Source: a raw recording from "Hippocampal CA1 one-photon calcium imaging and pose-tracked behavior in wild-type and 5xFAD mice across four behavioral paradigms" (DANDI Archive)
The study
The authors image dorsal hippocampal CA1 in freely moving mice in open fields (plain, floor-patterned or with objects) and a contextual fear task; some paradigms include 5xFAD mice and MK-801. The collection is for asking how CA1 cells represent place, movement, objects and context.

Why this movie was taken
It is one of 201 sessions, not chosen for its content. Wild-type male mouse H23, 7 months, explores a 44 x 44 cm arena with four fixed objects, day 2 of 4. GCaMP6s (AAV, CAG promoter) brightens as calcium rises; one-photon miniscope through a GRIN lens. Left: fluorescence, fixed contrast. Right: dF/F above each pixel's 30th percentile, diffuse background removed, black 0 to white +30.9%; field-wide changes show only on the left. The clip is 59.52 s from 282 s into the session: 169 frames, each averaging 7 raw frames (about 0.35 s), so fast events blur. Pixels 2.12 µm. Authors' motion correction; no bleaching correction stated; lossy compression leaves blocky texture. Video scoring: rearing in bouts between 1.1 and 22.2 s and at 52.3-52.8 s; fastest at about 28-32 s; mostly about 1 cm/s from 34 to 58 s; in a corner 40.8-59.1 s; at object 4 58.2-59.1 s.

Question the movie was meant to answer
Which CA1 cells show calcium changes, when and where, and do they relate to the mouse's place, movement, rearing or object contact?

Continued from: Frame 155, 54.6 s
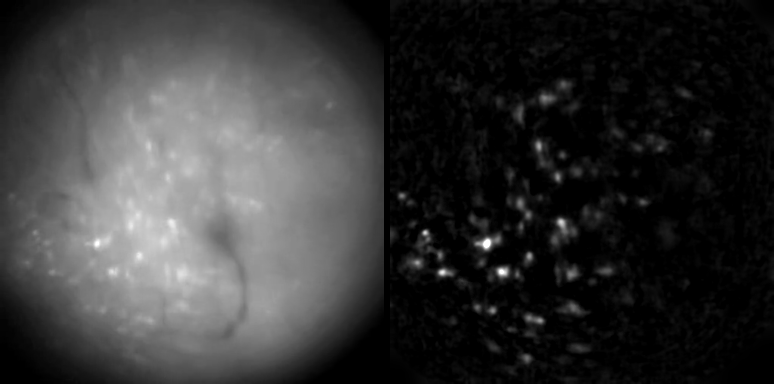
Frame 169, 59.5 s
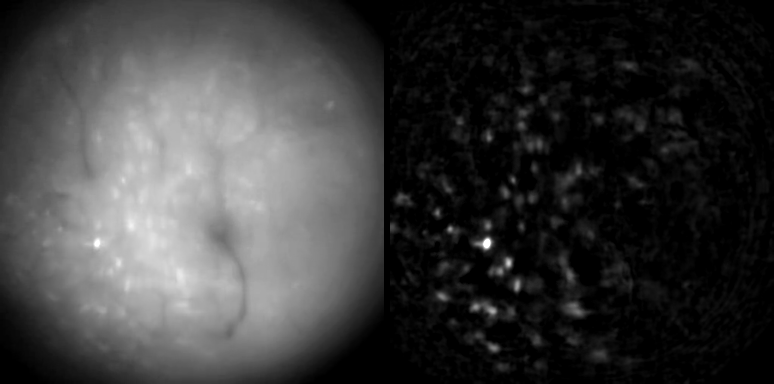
One CA1 cell near the outer edge of the dense patch keeps firing throughout, while the cells around it keep changing. It stays at the top of the dF/F scale from 54.6 to 59.5 s, probably through repeated spiking, and a short streak on its outer side may be one of its processes. Its activity precedes arrival at object 4 (58.2 s) and outlasts scored contact (to 59.1 s), so contact neither starts nor ends it.

Its bright neighbour fades by 57.0 s, as a close pair slightly deeper lights up and holds to 58.8 s. A mid-patch cell peaks at 57.7 s and one on the sustained cell's outer side at 58.1 s, then both weaken. These start before scored contact; approach or attention could recruit them. Two small cells, one beside the sustained cell and one at the outer edge, begin at about 58.1 s, peak at 58.5 s and weaken by 59.5 s. Their timing matches contact to within a frame, but they are weak, there is only one contact, and the mouse starts moving faster at the same time, so they cannot be called an object response.

The raw glow rises by about 10% across the field and outlines soften at the end, as the mouse speeds up, so the blurred late signals may include neuropil or defocus. Across the clip, turnover continues through rearing, running and slow movement, but place coding remains untested without a full track and repeated visits.

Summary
CA1 pyramidal cells fire bursts when CA3 and entorhinal input overcomes local inhibition. Calcium then enters and GCaMP6s brightens; signals here typically fell to half in about 2 s. Throughout the clip a scattered minority of cells was active, and its membership kept changing.

One outer-edge cell stayed at the top of the scale from the start to 17.4 s, the longest hold in the clip. Around it, activity peaked twice, at 4.3–4.6 and 14.2–14.5 s, both in scored rears. A local group fired nearly together at 12.4–13.1 s, between rears, and neighbours around the straight vessel followed one another at 15.9–18.4 s. Activity thinned as the mouse sped up to its fastest running (30–32 s). At 31.9–32.6 s, as it slowed and reached the wall, the dense patch made its sharpest change of pattern. Only about a fifth of sites active at 21–32 s were active at 33–42 s, against roughly 40–55% between other successive 10 s blocks. At about 1 cm/s, one cell held from 34.7 to 44.3 s and probably fired again at 53.5 s; another held from about 53 s to the end. Tissue beyond the curved vessel stayed mostly quiet. Sideways motion was under 1 µm, but focus or depth changes probably exaggerated some turnover.

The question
Partly. The movie shows which sites change and when: compact cells at 8.1, 34.0–36.5 and 52.8–59.5 s are clear in both raw fluorescence and dF/F.

Rearing is a weak lead. In the first 24 s, new onsets were about twice as frequent during rears as between them (shuffle p about 0.03). Yet raw glow and sharpness rose with the rears too, no set of cells repeated across rears beyond chance, and the bright area showed no significant rise during rears in this mouse's day 1 clip or in two other wild-type mice. Cells also start between rears (12.4, 15.9 s) and during slow movement (36.5–39.7 s), so neither a rear in progress nor fast running is required. Running did not raise the number of bright cells, although the field-wide glow tended to follow speed. At 52.3–52.8 s some cells led the rear and one began within it. At object 4 (58.2 s) two weak cells started with contact, too little to call a response. Place coding is untested without a full track and repeated visits.

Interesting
1. Some cells hold calcium for 10–17 s while neighbours fade within about 3 s. This could reflect lingering in a place field, a different cell type, or an overloaded cell. I am confident of the contrast, not the cause; the 17 s hold spans corner, wall and centre zones, which makes a single place field less likely for that cell. Test with a position track, cell-type labelling and faster or voltage imaging.

2. The active set was largely replaced at about 32 s while the vessels stayed in place. A new place, the end of running, or a depth change limited to the patch could do this. I am confident of the switch, and unsure how much is firing. Test with repeated centre-to-wall crossings and two-plane or two-photon imaging.

3. Active cells kept changing while the mouse stayed in one corner (40.8–59.1 s), and at least one site fired twice there. Internal sequences, head direction or attention could cause this. Turnover is fairly certain; sequence order is unknown. Test with head tracking, hippocampal field recordings and a search for repeated firing order, after checking for focus changes.

